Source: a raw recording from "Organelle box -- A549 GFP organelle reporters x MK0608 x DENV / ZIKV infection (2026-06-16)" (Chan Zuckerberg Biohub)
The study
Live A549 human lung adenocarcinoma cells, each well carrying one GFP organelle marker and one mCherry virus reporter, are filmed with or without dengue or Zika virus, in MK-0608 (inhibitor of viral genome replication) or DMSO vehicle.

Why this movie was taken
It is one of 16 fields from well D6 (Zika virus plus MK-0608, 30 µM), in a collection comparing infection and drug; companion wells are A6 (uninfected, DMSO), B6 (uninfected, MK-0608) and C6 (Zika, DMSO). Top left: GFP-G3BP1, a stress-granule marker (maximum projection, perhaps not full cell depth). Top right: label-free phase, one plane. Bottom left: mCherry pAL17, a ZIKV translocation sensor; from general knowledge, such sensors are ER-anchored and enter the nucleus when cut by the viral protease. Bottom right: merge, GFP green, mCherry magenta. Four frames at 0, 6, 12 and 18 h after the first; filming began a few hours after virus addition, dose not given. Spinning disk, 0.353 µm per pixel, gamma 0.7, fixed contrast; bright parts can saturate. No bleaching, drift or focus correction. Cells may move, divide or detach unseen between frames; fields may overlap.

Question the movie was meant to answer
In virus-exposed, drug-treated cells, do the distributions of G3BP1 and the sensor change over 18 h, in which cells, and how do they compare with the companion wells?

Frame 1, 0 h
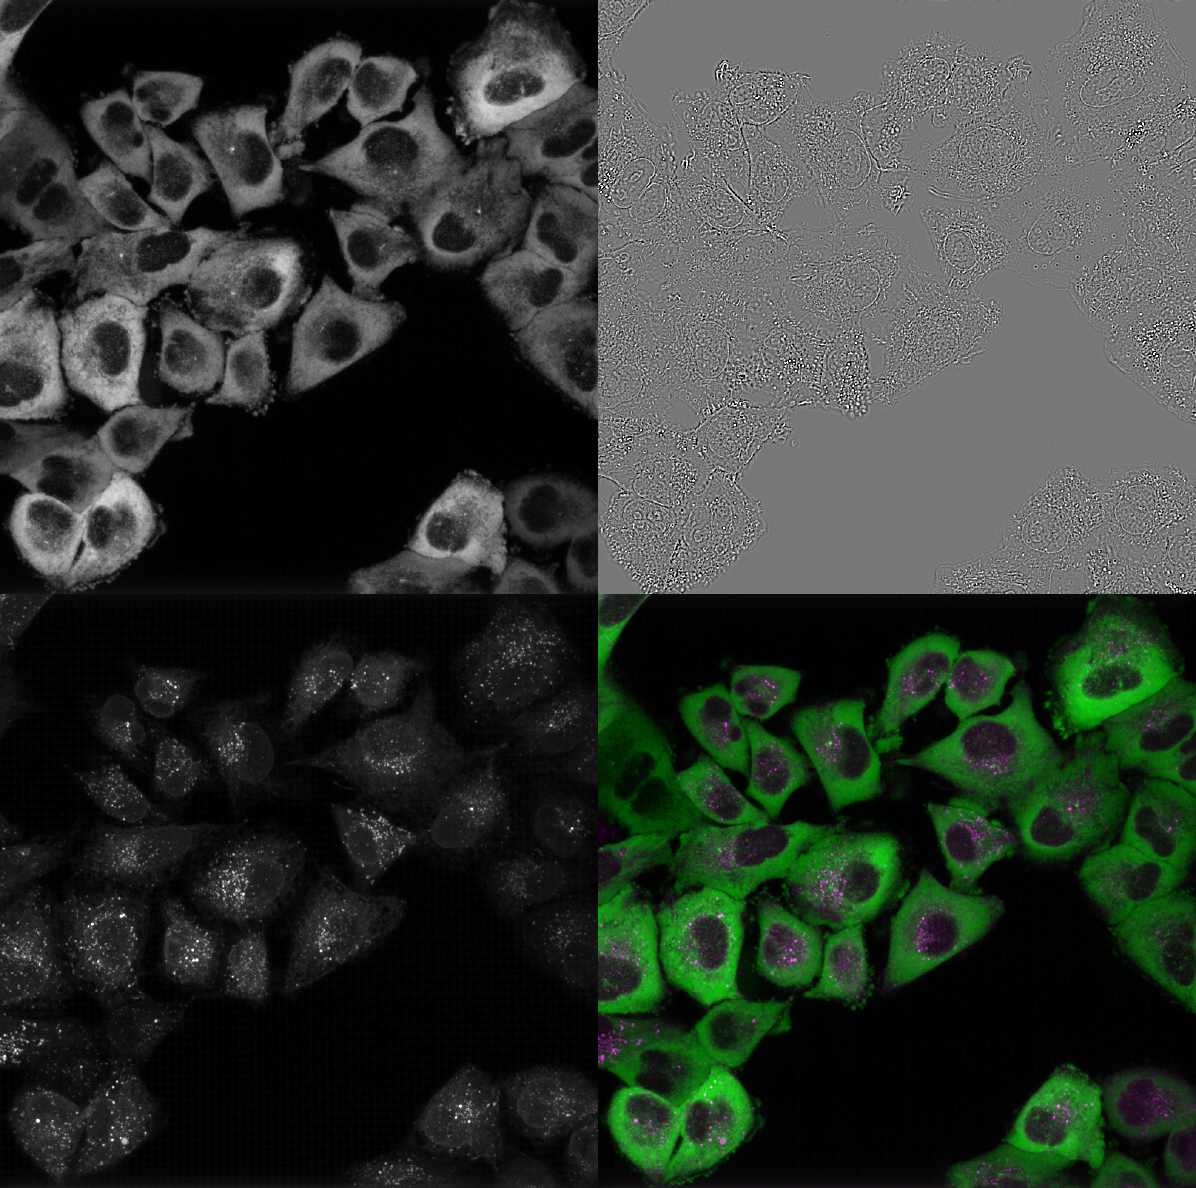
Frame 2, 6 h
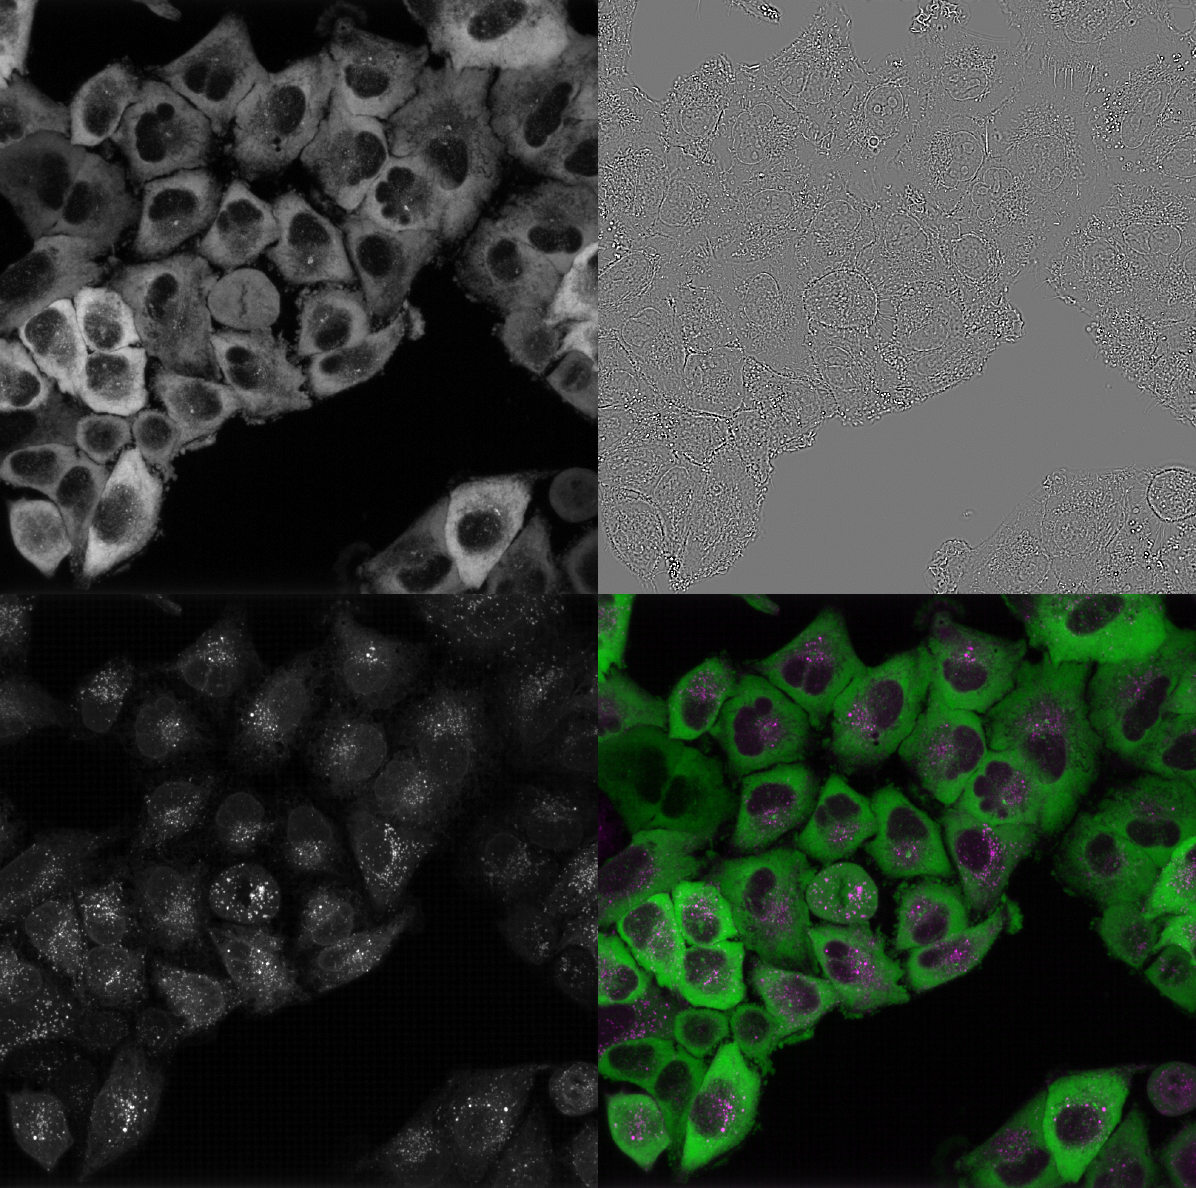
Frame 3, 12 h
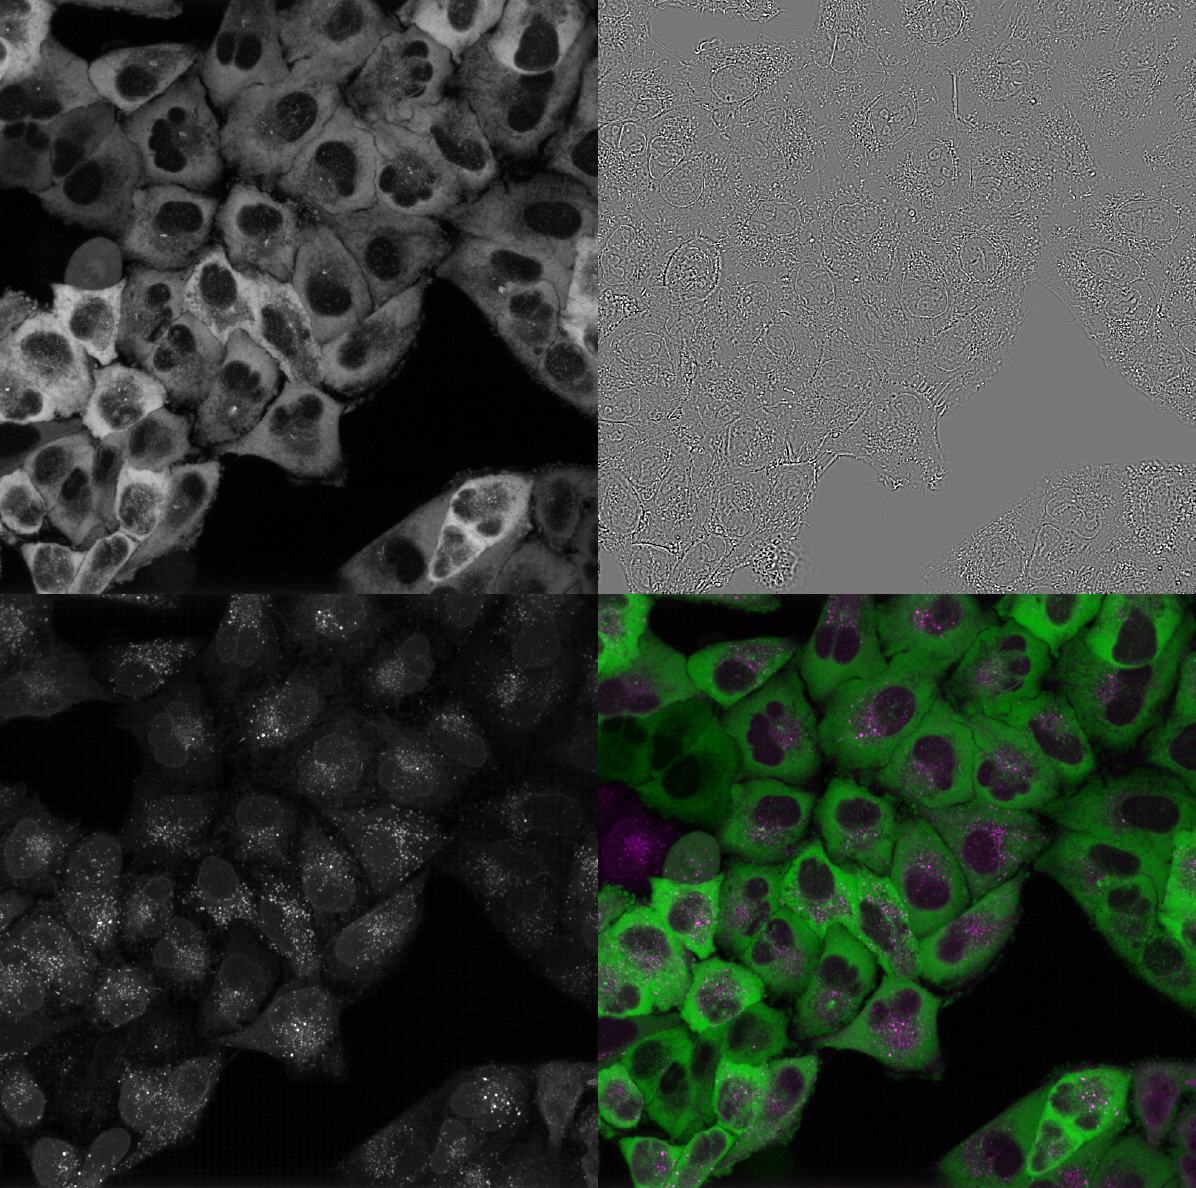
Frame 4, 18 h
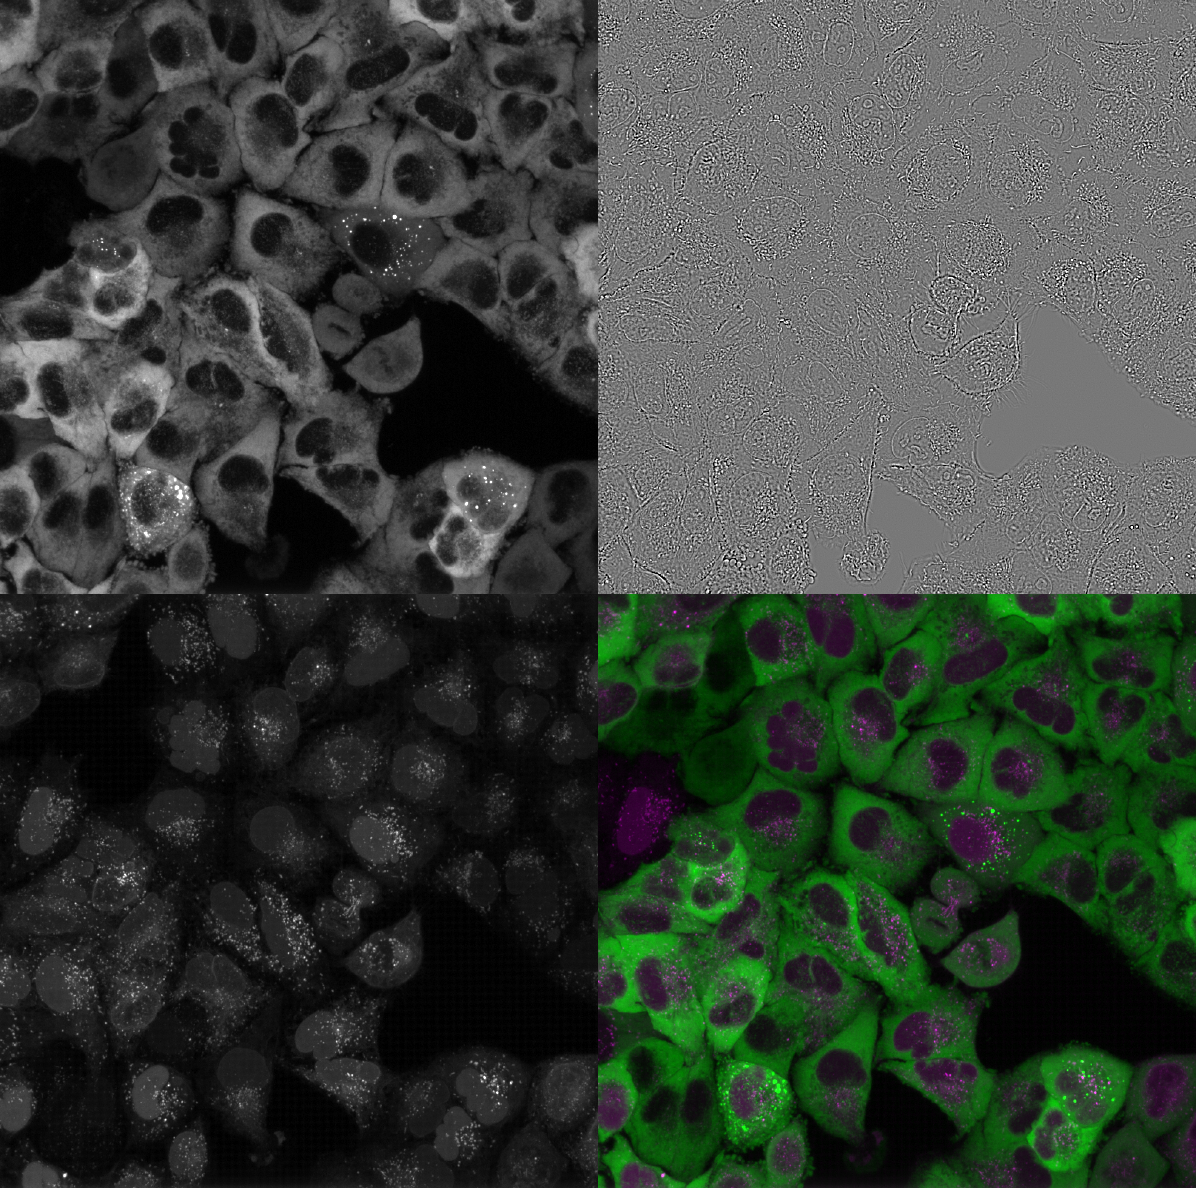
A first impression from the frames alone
Sensor enters nuclei across much of the island in one six-hour step despite MK-0608. The frames show many nuclei changing from faint sensor discs at 12 h to discs clearly above the nearby cytoplasm at 18 h. The shift is broad and looks graded, not confined to a few bright cells. The notes report no such rise in A6 or B6, and a larger, earlier one in C6. If the drug let only rare genomes escape, a few strongly filled nuclei among dark ones would be expected. A broad shift would fit most cells carrying a slowed infection that passes a protease threshold at similar times, or late loss of drug potency. This is inference, because infection is not labelled.

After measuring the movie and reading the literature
Zika protease sensor enters nuclei later under antiviral
In two filmed fields of one well given Zika virus plus the replication inhibitor MK-0608, the protease sensor moved into the nuclei of 52 of 78 measured cells by 18 hours, a stage that the one undrugged infected field examined had reached by 12 hours, while uninfected fields did not change.

What is not shown comes first. Infection is unlabelled, each arm is one well, only one undrugged infected field was measured, and sensor cleavage is assumed from the design of such sensors (general knowledge; PMC9640912). The cause of the timing difference is therefore inferred.

What is seen: in the main field nuclei are mostly rim-outlined until 12 h and many are filled at 18 h. The nucleus-to-ring ratio is flat and then rises from 1.44 to 2.42 (p=6e-7). Nuclei above the uninfected 95th percentile go from 4 of 37 to 21 of 32. Fourteen of 16 matched cells rose, against 9 of 19 in the previous step. Nuclear intensity alone rose in 12 of 16 matched cells but not significantly across all cells (p=0.14); part of the ratio change is loss around the nucleus, as release from the ER would also give.

The second drugged field repeats it (31 of 46 at 18 h), but 12 of 46 had crossed by 12 h, so a single shared step is a feature of the main field and of 6 h sampling. Uninfected fields stay low: 2 of 46, 2 of 41 and 0 of 55.

The undrugged infected field crosses earlier: 25 of 37 at 12 h, 23 of 33 at 18 h. Both drugged fields are below it at 12 h (p=3e-5, 2e-4) and reach similar ratios by 18 h. The resemblance is imperfect: main-field nuclei at 18 h are still dimmer than undrugged ones at 12 h (p=0.012), and whether the drugged ratio ends lower depends on the percentile used (p=0.014, 0.025 or 0.11, 0.11).

Processing: GFP is a maximum projection, and the sensor panel's depth handling is not stated. Projection adds cytoplasmic haze to nuclei and blurs absolute ratios; puncta were reduced by percentiles, not removed. It could move the baseline, but it applies to every well and cannot by itself explain a rise only in infected wells. Only 2 of 16 D6 fields were measured, and missed or lobed nuclei limit the counts; looser limits gave 26 of 46, 35 of 58 and 37 of 54 at 18 h in D6_1, D6_9 and C6_1.

The simplest reading is partial inhibition that delays infection. The first reader's point against rare escape is supported; a single shifted peak, shared threshold time or late drug loss is not. Unequal virus between wells and protease from incoming genomes remain open.

No paper accompanies the record. Published partial inhibition near this dose in Vero cells makes it ordinary; the live timing is the new part. It suggests that counting positive cells only at 18 h could miss the effect.

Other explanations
1. Less effective virus or a position effect in D6, drug doing little: about 20%. Similar responder counts argue against far less virus; a single well cannot exclude it.
2. Protease made from incoming genomes accumulates slowly without replication: about 10%. It fits a late, weaker nuclear signal; viral RNA staining is needed.
3. Late loss of drug potency after a full block: about 7%. D6_9 with 12/46 responders at 12 h fits slowdown slightly better, but does not exclude it.
4. Infection-linked nuclear-barrier or stress effect without sensor cleavage: about 2%. Nuclear levels exceed the surroundings, which suggests import; a cleavage-resistant sensor is needed.
5. Drug alone, density or imaging: about 1%. B6 fields reach 89-99% cover with no rise.

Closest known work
Nearest, PMC4862633 (opened, passages read): 7DMA, which is MK-0608 (name match from general knowledge), against Zika in Vero cells. Same: drug and virus; EC50 1.3-20 µM by assay and only a 1.7 log10 fall in viral RNA at 22 µM, so 30 µM may be incomplete. Differs: antigen nearly blocked at 11 µM (72 h), which speaks against easy breakthrough; bulk or fixed readouts; no A549, no live protease sensor.
PMC9640912 (opened, passages read): ER-anchored nuclear reporter freed by flavivirus protease; nuclear entry from about 8 h of dengue infection in living cells. No nucleoside inhibitor in passages read.
PMC12336820 (opened, passages read): same reporter family, nuclear signal from about 12 h of dengue infection in U2OS cells; timing depends on cleavage sequence. No MK-0608 passage returned.
PMC5697845 (listed only): NS3-triggered nuclear reporter for dengue titration.
Left as new: live, per-cell timing of the sensor under MK-0608 in A549. Not found in my searches, which is not proof of absence.

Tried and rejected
First segmentation took gaps as nuclei and used a failing background estimate; replaced. One-peak versus two-peak models: failed the positive control. My estimate of unchanged cells (6% and 22%) has wide intervals (0-32%, 7-47%) and assumes unchanged cells match B6, so I do not rely on it. G3BP1 granule score called 17 of 46 and 19 of 41 uninfected B6 nuclei positive at 18 h, so not used; by eye some cells with filled nuclei carry bright granules at 18 h. A robustness run gave no output and was split into; the looser segmentation was not checked by eye. A folder named other9 was in the sandbox though I had not opened it; its numbers printed in a check and view_frames refused it. Its identity is unverified and it lies outside my five opened movies, so it is excluded.

